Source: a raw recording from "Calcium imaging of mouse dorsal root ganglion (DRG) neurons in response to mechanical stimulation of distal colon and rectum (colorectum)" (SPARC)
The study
The authors image DRG (T12 to S1) kept ex vivo in warm Krebs solution and still connected to the colorectum, to characterise how colorectal afferents respond to mechanical and chemical stimuli and where their cell bodies lie.

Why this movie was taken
It is one of many recordings made to find stimulus-responsive neurons; nobody chose it for what it shows, and it may be uneventful. It shows the S1 DRG of mouse 20200901 (saline group; sex not given). VGLUT2 sensory neurons express GCaMP6f (brighter when calcium rises); widefield. Only a small share of neurons serve the colon. Stimulus, read from the file name: graded colorectal distension, steps from 15 to 60 mmHg; onset times not recorded. Left: fluorescence as deposited, reduced in size. Right: same field, aligned, each spot's rise over baseline relative to its surroundings (black none, white 6%), lightly smoothed in space and time; it hides field-wide changes, and focus shifts, movement or debris can light it up. Rings or crescents there when tissue shifts are probably dust on the optics. 175 frames, one in 7 of 1225 kept, so brief events can be missed. No time stamps (complete recordings last about 30 to 35 s); scale unknown.

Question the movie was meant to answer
Do any neurons in this ganglion change their calcium signal during colorectal distension, and if so which, when and how?

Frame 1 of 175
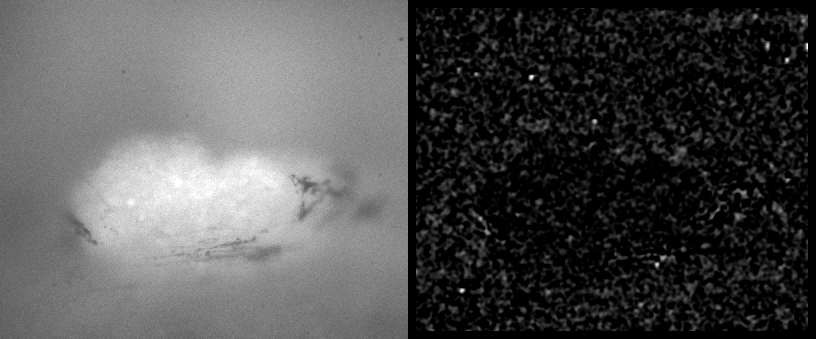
The S1 dorsal root ganglion is a packed cluster of sensory cell bodies, seen here as a bright, two-lobed mass. Each neuron is pseudounipolar, sending one axon branch to the periphery and one toward the spinal cord. From other work, sacral ganglia supply the colorectum mainly through the pelvic nerve. Stretch of the gut wall opens mechanically gated channels in the afferent endings; spikes travel toward the cord and can also invade the soma, where voltage-gated calcium channels open and GCaMP6f brightens. Graded distension from 15 to 60 mmHg therefore tests which cell bodies receive gut input, and whether they have low or high thresholds.

At this moment the ganglion appears quiet. The VGLUT2 neurons give a diffuse resting glow, with a few somata standing out, probably from higher expression, resting calcium or a shallower position; light from deeper cells blurs most outlines. No soma-shaped rise over baseline stands out within the ganglion. The small specks in the change map lie mostly outside it or along the dark streaks at its lower edge, perhaps pigment or connective tissue, so slight movement or debris explains them better than firing. Whether distension has begun is unknown, and colon afferents should be few.

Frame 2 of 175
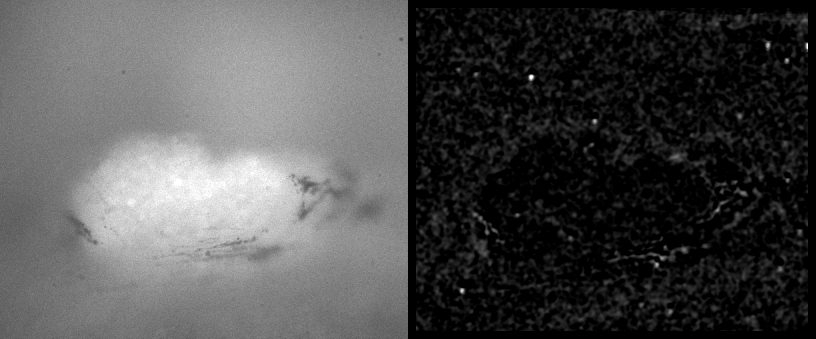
The ganglion's neurons remain quiet, and the tissue itself lies still. Thin lines of apparent rise follow the dark strands along the lower margin and at both ends, while the interior, where the cell bodies are packed, stays flat. A firing afferent should brighten as a rounded soma; threadlike rises hugging dark structures are what tissue resting at a slightly different position or focus from the baseline would produce. They were already faint in the opening frame and the ganglion has not shifted since, so they record where the tissue sits, not a new event. Axons could also make thin signals, but they would not be expected to trace the strands this closely.

With no movement and no calcium change, nothing yet suggests that the colon is being stretched. This looks like a resting period, against which a later pull or response could be judged. The isolated points outside the ganglion persist in the same places, which fits debris or dust rather than neurons.

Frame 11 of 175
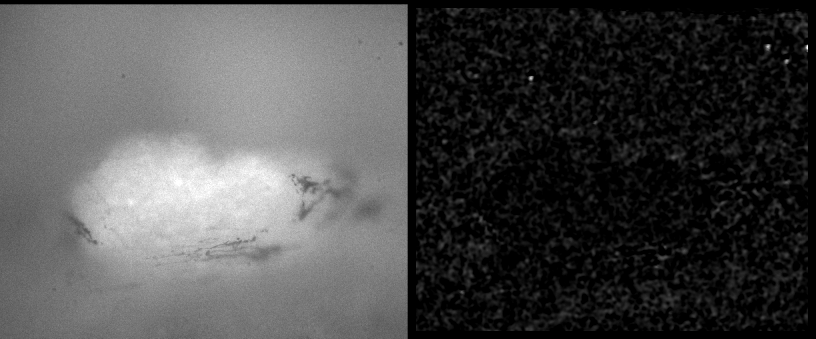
The ganglion is pulled for the first time, while its neurons still give no convincing calcium response. The tissue is motionless through frame 8, then moves steadily from frame 9, as the black edge entering the deposited image shows; the strand lines and specks dim with it. Filling of the colon, passed along the attached nerve, would be expected to move the ganglion in this way, so this is a plausible start of the first pressure step, though a bath disturbance cannot be excluded from one movement. The packed somata stay flat as the pull builds.

One ambiguous change lies just beyond the outer end of the larger lobe, beside the dark strand. A faint haze there gathers into a rounded patch between frames 3 and 8, rising 1 to 2%, and fades as the pull proceeds. It grows while the tissue is still, so this movement did not create it. A deep, blurred cell could look like this, but the patch is much broader than the visible somata and lies outside the cell-rich tissue, so a slow change in background haze is at least as likely.

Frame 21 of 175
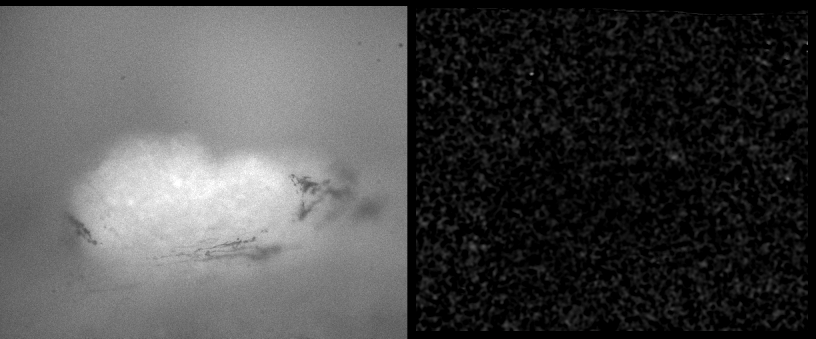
The ganglion is held in its pulled position, and its neurons stay essentially at rest through this interval, roughly two seconds if the whole recording lasts 30 to 35 s. The black border reaches its new width by about frame 12 and then changes only slightly, as tissue under a maintained pull would. If the colon is holding pressure, a slowly adapting afferent above threshold should now keep GCaMP6f raised, yet the packed interior shows no rounded rise above flicker and the bright somata keep their steady glow. The haze beyond the larger lobe does not return.

One place deserves watching. At the upper margin of the smaller lobe, a very faint spot recurs in most of these frames, looking more like a streak around frames 18 to 19. It was already lit before the pull began, so it is not a response to it; a slow change at the ganglion's bright edge is a likelier cause than a firing soma.

The silence could mean that a low pressure is below threshold, or that few colon afferents lie in view.

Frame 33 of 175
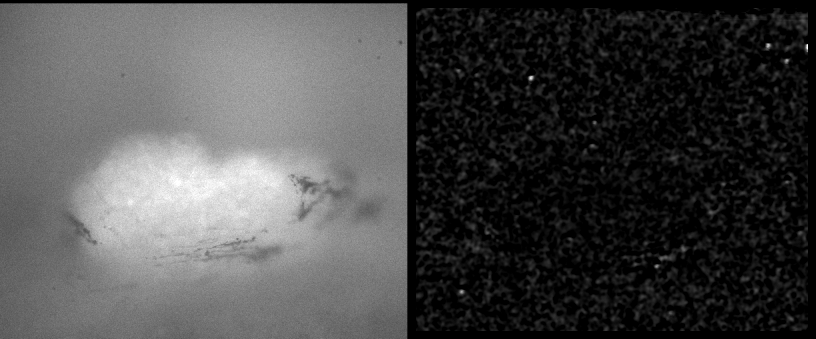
The first pull is held for about 4 s and then let go, without a clear response from any neuron. The tissue stays displaced until frame 31, then moves back over the next frames, as the narrowing border shows, and the lower strands and isolated specks light up together because the tissue is returning toward its earlier position. A start, a steady hold and a release of this length fit a pressure step better than random drift, although one cycle alone does not prove it. The packed somata stay flat throughout the hold.

The weak spot at the upper margin of the smaller lobe is most compact near frame 23, flickers through frame 27 and is almost lost by frame 31. A blurred soma firing a few spikes could do this, but the bump is under 1%, close to noise, and it rides on a slow fading of this bright edge that began before the pull. It is a weak candidate at best.

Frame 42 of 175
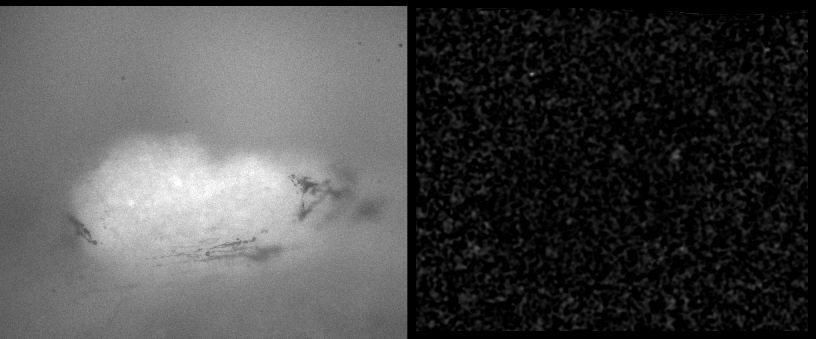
The ganglion comes to rest and is then pulled a second time, with its neurons still near rest. The release finishes by about frame 36, and the strand lines at both ends and along the lower margin stand out with the specks while the tissue rests. At frame 41 it jumps back in the same direction as before and is almost fully displaced by frame 42, within roughly 0.4 s, and the lines fade. This second start comes 32 frames after the first, about 6 s, after a rest of only about 1 s. A repeated hold and release begins to look like programmed colonic filling passed along the nerve; random drift would be less orderly.

As the pull begins, the faint patch at the upper margin of the smaller lobe is visible again, clearest at frame 42. A stretch-sensitive soma firing at the onset remains possible, but the rise is only about 0.3% and falls within noise, and the bright edge there also depends on position. The packed interior shows no clear response.

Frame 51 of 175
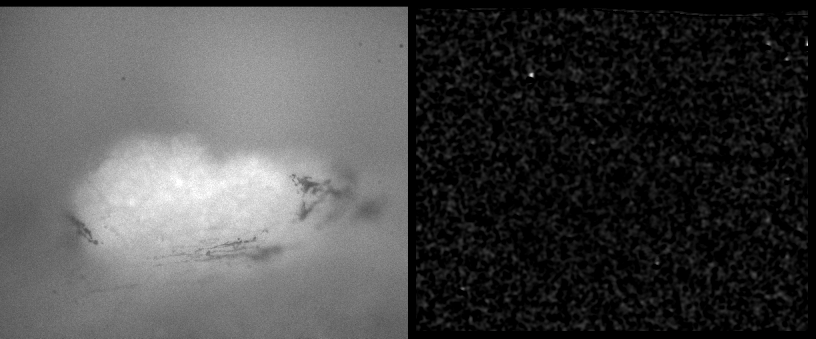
The second pull is now held, and the ganglion's neurons stay at rest over this interval, roughly 1.5 to 2 s. The tissue keeps its displaced position and creeps only slightly further, as a soft nerve and ganglion would under steady tension. Nothing shows the sustained rise expected from a slowly adapting stretch afferent held under pressure.

At the upper margin of the smaller lobe, the faint patch persists through frame 43 and is lost in the noise by frame 45 while the pull continues. A weak GCaMP6f transient at the onset of stretch could be this brief, but so could flicker, and its size does not separate the two.

The strongest points in the change map lie outside the ganglion and match small dark dots in the deposited image. They sharpen as the tissue moves past them, so they are dust on the optics, and they serve as fixed marks showing that the pull is still on.

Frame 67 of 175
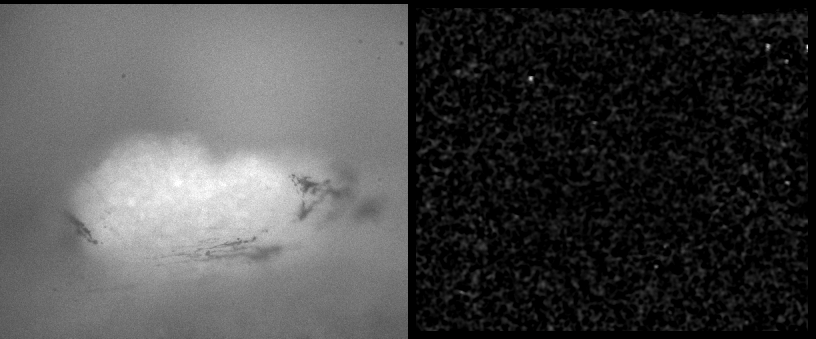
The ganglion's neurons remain at rest while the second pull is held to its end and released. The tissue stays displaced until frame 64, then springs back by frame 67 as the border narrows and the dust specks move together relative to the aligned ganglion. The hold lasts about 24 frames, 4 to 5 s, almost the same as the first. Equal holds suggest a timed colonic stimulus tugging on the nerve, and a published version of this preparation uses 5 s pressure steps driven by computer-controlled valves (PMC6513768).

No soma-shaped rise appears among the packed cell bodies, the somata that stood out keep their steady glow, and the candidate at the upper margin of the smaller lobe does not return. A slowly adapting afferent under suprathreshold pressure should keep GCaMP6f raised over such a span. If this is the second step, any afferent it drives lies too deep, out of view, or fires too little to detect.

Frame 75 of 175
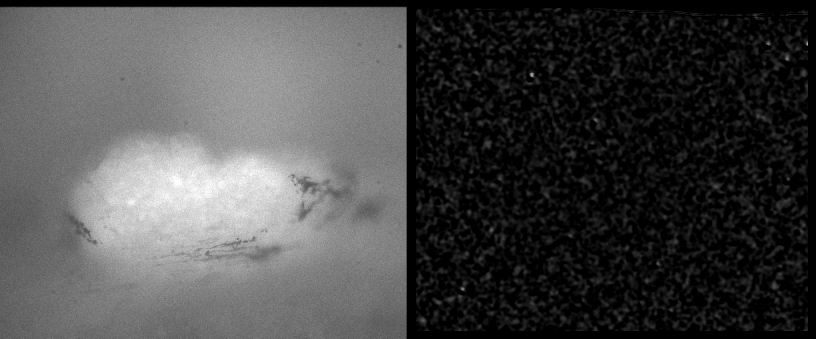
A third pull begins, and the ganglion's neurons still give no calcium response. The tissue rests, settling slightly, until frame 73, with the lower strands and those at the tapered end faintly lit around frames 70 to 72. Between frames 73 and 75 the border widens abruptly, the strands and specks dim together, and the new position holds. The three pulls have started at frames 9, 41 and 74, nearly equal intervals of about 6 s. That regularity is very hard to explain by bath flow or spontaneous contraction and probably marks the programmed pressure steps. A second recording of this ganglion during distension shows pulls within a frame or so of the same times.

The packed somata stay flat as the pull starts, when a rapidly adapting afferent should fire most. A tiny point at the upper margin of the larger lobe is too small for a soma and vanishes as the tissue moves, so it is probably dust.

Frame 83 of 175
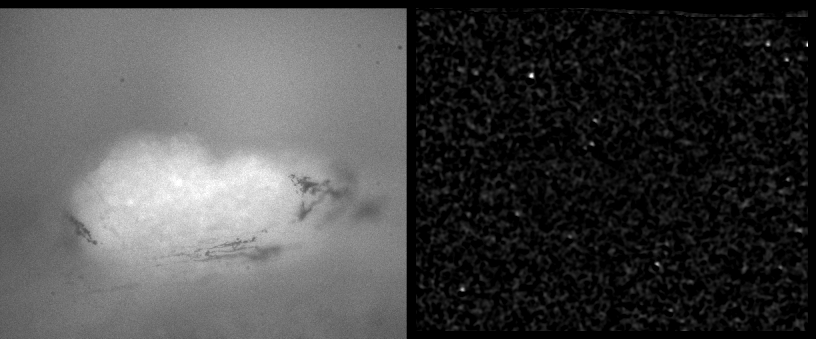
The ganglion's neurons remain at rest while the third pull is held and creeps a little further over roughly 1.5 s. The slow extra movement is what elastic tissue does under steady tension, or what continued filling of the colon would add. The somata that stood out keep their steady glow, no cell-sized rise appears, and the candidate at the upper margin of the smaller lobe stays silent.

Two tiny points inside the larger lobe deserve a check, because they lie over packed cell bodies. One is already faint at the start; the other emerges around frames 79 to 80 and persists. Both are much smaller than the visible somata, and they strengthen along with specks well outside the ganglion as the black border widens, so dust on the optics explains them better than GCaMP6f transients.

If the pulls mark rising pressure steps, this is probably the third, well into the range reported as noxious for mouse colon, above about 20 mmHg (PMC6513768). No visible soma signals it.

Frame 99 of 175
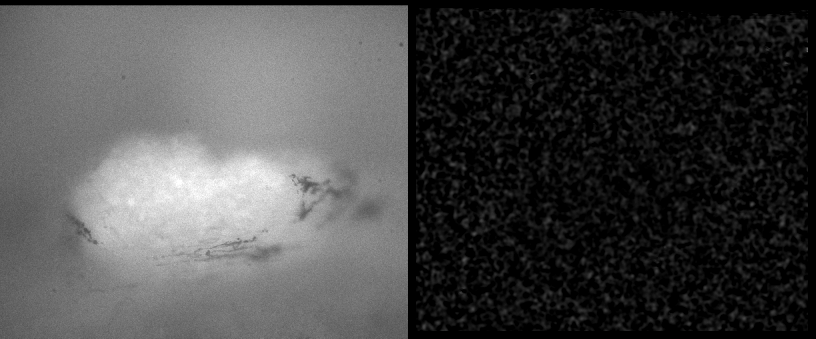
The third pull is held to frame 97 and then released, and no neuron responds to either. The hold lasts about 24 frames, like the two before it, and creeps steadily further than they did. Between frames 97 and 99, within about 0.4 s, the tissue springs back as the border narrows. The packed somata show no cell-sized rise during the hold, and those that stood out keep their resting glow. Emptying of the colon at the end of a pressure step, easing tension on the nerve, would produce this rebound.

The lower strands and those at the tapered end faintly return around frames 94 to 96, as a slight tilt or focus change during the pull would cause, and vanish with the release. The two points inside the larger lobe disappear too, so they were almost certainly dust.

At frame 99 a very faint smudge lies near the upper margin of the smaller lobe, close to the old candidate. It is barely above flicker and arrives with the shift, so it is not evidence of firing.

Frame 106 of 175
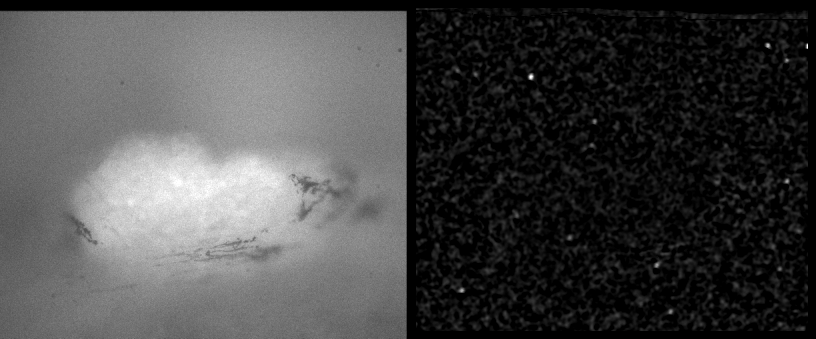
The tissue finishes settling and a fourth, stronger pull begins, with no neuron responding at its start. From frame 100 to 105 the ganglion is still easing back toward rest. Between frames 105 and 106 it jumps the other way, the border widens abruptly and the dust specks stand out. In this one step of about 0.2 s it moves further than in the whole of the second pull. The start comes 32 frames after the third, keeping the rhythm of about 6 s.

A larger pull on the same schedule is what the highest step of a rising pressure series should give, as the colon distends further and tugs harder on the nerve; the pressure itself is not recorded. A high-threshold afferent would be expected to fire now, but the packed somata show no cell-sized rise. The smudge near the upper margin of the smaller lobe is lost in the noise almost at once.

Two tiny points appear over the lower part of the larger lobe with the step, as points there did before, so they are dust.

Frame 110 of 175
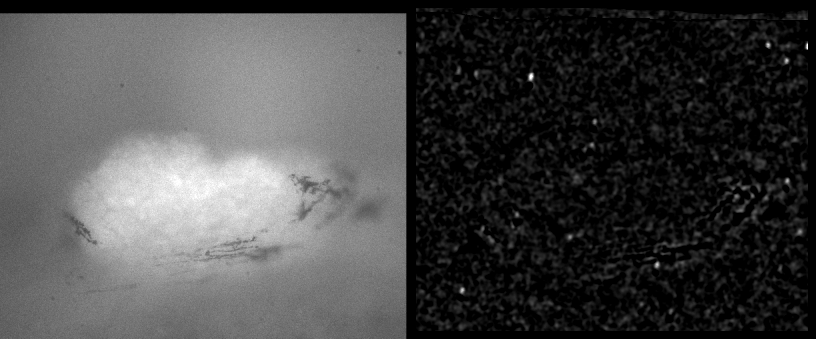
The fourth pull reaches its hold, the largest so far, and the ganglion's neurons still give no calcium response. The displacement grows slightly to frame 107 and then steadies. The strands along the lower margin and at the tapered end light up from frame 107 and persist at frame 110, when the opposite end joins faintly.

Axons leaving the tapered end could in principle give threadlike GCaMP6f rises. Here, though, the lines follow the dark strands and alternate with dark bands, and no packed soma brightens with them. The strands also have more contrast than at rest, so the pull has probably tilted or lifted the tissue into slightly sharper focus, which darkens them and brightens the gaps between. The points over the larger lobe barely change, consistent with dust.

Sharper focus makes the silence more telling: a superficial soma driven by this pull should be no harder to see than before. Strong stretch is probably reaching the colon wall without visibly recruiting a cell here.

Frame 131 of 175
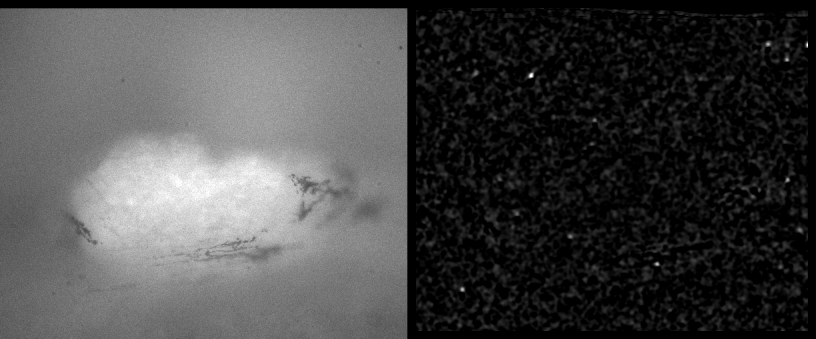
The fourth and strongest pull is held for about 4 to 5 s and then released, and the ganglion's neurons stay at rest throughout. From frame 110 to 129 the tissue keeps its pulled position, creeping a little further, and the strand lines persist, strongest at the tapered end around frames 124 to 127. Between frames 129 and 131 it springs back by more than half and the lines nearly vanish. The strands have their highest contrast during the hold and lose it on release, so the lines reflect a slight gain in focus, not calcium in axons.

No packed soma averages even about 1% above its level before the pull, apart from dust. Somata in another S1 ganglion of this series rise by about 4 to 10% during such a pull, so a response of that size would have been seen. The hold is again about 24 frames, matching the earlier three, which fits a timed pressure step far better than a contraction or handling. Any high-threshold afferent here is out of view, too deep, or too weakly driven.

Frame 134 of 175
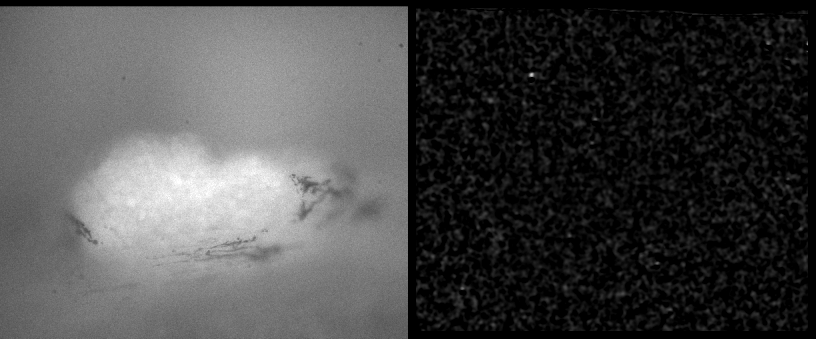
The ganglion's neurons remain at rest while the tissue settles most of the way back, over roughly 0.6 s. The black border narrows slightly more, the strand lines at the tapered end and along the lower margin vanish, and the dust points shrink together. The points over and just below the larger lobe fade with the rest, so they were not cells. A fast release that tails off into slow settling is what slack, elastic tissue would do once the colon empties and tension on the nerve ends, and it resembles the ends of the earlier pulls.

GCaMP6f in a soma typically takes up to a second or so to fade after firing, so a neuron driven strongly late in the hold might still glow now. None of the packed cell bodies does. Together with the flat signal during the hold itself, this makes a strong response to the fourth pull unlikely in the visible layer, though a weak or deep one could be missed.

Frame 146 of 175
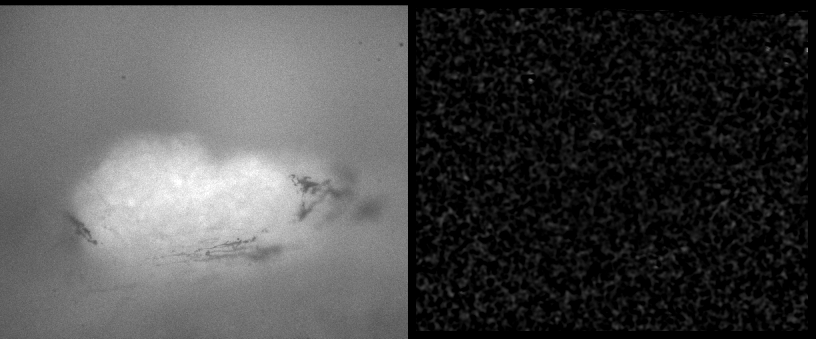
A neuron in the larger lobe probably fires briefly now, after the last pull has ended. Among the packed somata, a soma-sized spot jumps by about 3% between frames 139 and 140 and decays over the next four frames, under a second. Its peak is about six times the frame-to-frame noise, the tissue is nearly still, and no dust crosses it. A fast rise and slower fall is the course GCaMP6f takes after a few spikes, and a published version of this preparation counts a 3% rise within 200 ms as a transient (PMC6513768).

A second patch, at the lobe's upper margin, brightens by about 2% from frame 135, stays up to frame 139 and then fades. It could be another cell, but it sits on the ganglion's bright edge, close to where a dust dot lay during the pull, so it is less secure. A faint smudge near the lobe's end at frames 139 to 140 may be flicker.

Both start after the fourth pull is released, by roughly 1 and 2 s, and no fifth pull comes near frame 138. They are therefore not responses to held pressure; spontaneous firing or a discharge after the stretch would fit.

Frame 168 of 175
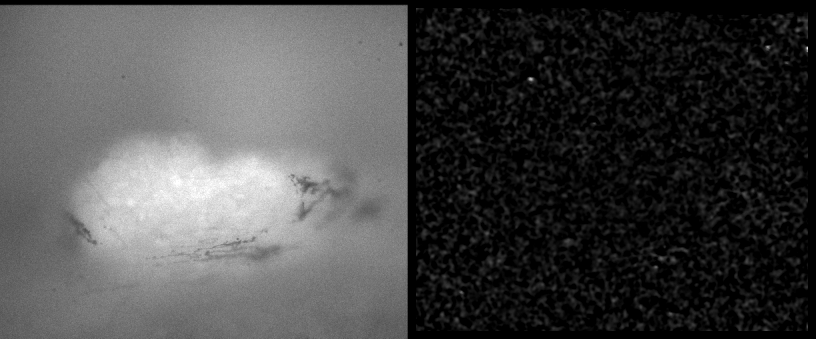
The ganglion's neurons return to, and stay at, rest for about another 4 s. The cell in the larger lobe that brightened near frame 140 does not fire again visibly, and the patch at the lobe's upper margin fades slowly to its earlier level. The packed somata show no cell-sized rise that holds from one moment to the next, and a dim smudge at the larger lobe's outer edge near frame 164 is no stronger than flicker.

No further pull occurs. The tissue only settles very slightly, so the series of four timed pulls appears to be over and the colon is probably at low pressure again. Silence is what stretch-sensitive afferents should show without stretch, so the lack of a repeat does not argue against the earlier transient being real. It does leave open whether that cell serves the colon or fired by chance.

Faint lines return along the lower strands and, around frame 164, at the tapered end, then dim partly by frame 168, as a slight focus change would produce. The strongest point lies outside the ganglion and matches a dust dot.

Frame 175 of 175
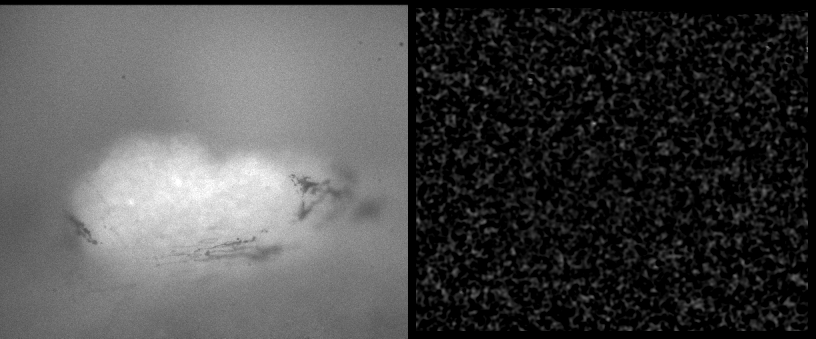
The ganglion's neurons end the recording at rest: over this last interval, roughly 1.3 s, no packed soma rises over baseline and the candidates in both lobes stay silent. The tissue also lies still, as it should once the colon is no longer being stretched. The graininess that increases at frame 175 covers empty background as well as ganglion, so it probably reflects less smoothing at the end of the recording, not widespread firing. A tiny point just above the notch between the lobes matches a dark dot off the tissue.

Across the movie, then, four regularly timed pulls, probably the four pressure steps, pass without a visible soma responding to any of them. One cell in the larger lobe gives a brief, convincing transient near frame 140, about 2 s after the last pull ended; the other patches remain unproven. Colon afferents may be absent from the visible layer, too weakly driven, or missed by sparse sampling and blur. In earlier work only 8.3% of recorded colorectal afferents lay in S1 (PMC6513768), so this silence does not show that the ganglion lacks distension-sensitive neurons.

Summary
VGLUT2 sensory neurons of the S1 ganglion send one axon branch to the periphery and one to the spinal cord. In colon afferents, wall stretch should trigger spikes; those that invade the soma admit calcium and brighten GCaMP6f. The ganglion is still at first, then pulled and held four times (frames 9 to 31, 41 to 64, 74 to 97 and 106 to 129). Each hold lasts about 4 to 5 s, starts are 32 to 33 frames (about 6 s) apart, and the last pull is about twice as large as the first. This is probably the colon tugging on the nerve at each pressure step. The packed somata stayed at rest through all four.

About 2 s after the fourth release, one soma-sized spot in the larger lobe jumped by about 3% (frame 140) and decayed by frame 144, as a briefly firing neuron would. A patch at that lobe's upper margin (from frame 135) is less secure, and the faint spot on the smaller lobe's margin was already present before the first pull. Strand lines followed position and focus, which sharpened slightly during pulls. The ganglion ended quiet.

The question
No visible neuron changed its calcium in step with distension. Onset times are not recorded, but the pulls supply them: they are regular, and a second recording of this ganglion shows them at nearly the same frames. Published work with this preparation used steps of 15, 30, 45 and 60 mmHg, each 5 s (PMC6513768), so the pulls probably follow that order. During no hold did a soma average more than about 1% above its resting level. Somata in another S1 ganglion of the series rose by about 4 to 10% during such pulls, so responses of that size would have been seen here. The one convincing transient, at frame 140, came after the last pull and is not a response to held pressure. Deep, weak or very brief responses could still have been missed, and S1 held only 8.3% of the colorectal afferents recorded in that work.

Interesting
1. The ganglion's own movement appears to record the stimulus. I am confident of the four timed pulls and fairly confident that they are the pressure steps; matching each to a pressure is inferred. A logged pressure trace would settle it, and a run with the valves off should abolish the pulls.

2. The cell near frame 140 could be firing spontaneously or discharging after stretch ends. Confidence that it is a real transient is moderate to high; that it serves the colon, low. Full-rate traces, repeated distensions and electrical stimulation of the pelvic nerve would show whether it fires again after release and whether its axon reaches the gut.

3. Dark, granular strands lie along the lower margin and both ends. They may be pigment cells, which occur in the brain's coverings in pigmented mice (PMC4658736), or vessels or connective tissue. Confidence is low to moderate. Brightfield imaging and melanin or vessel staining would identify them and show whether they hide neurons.

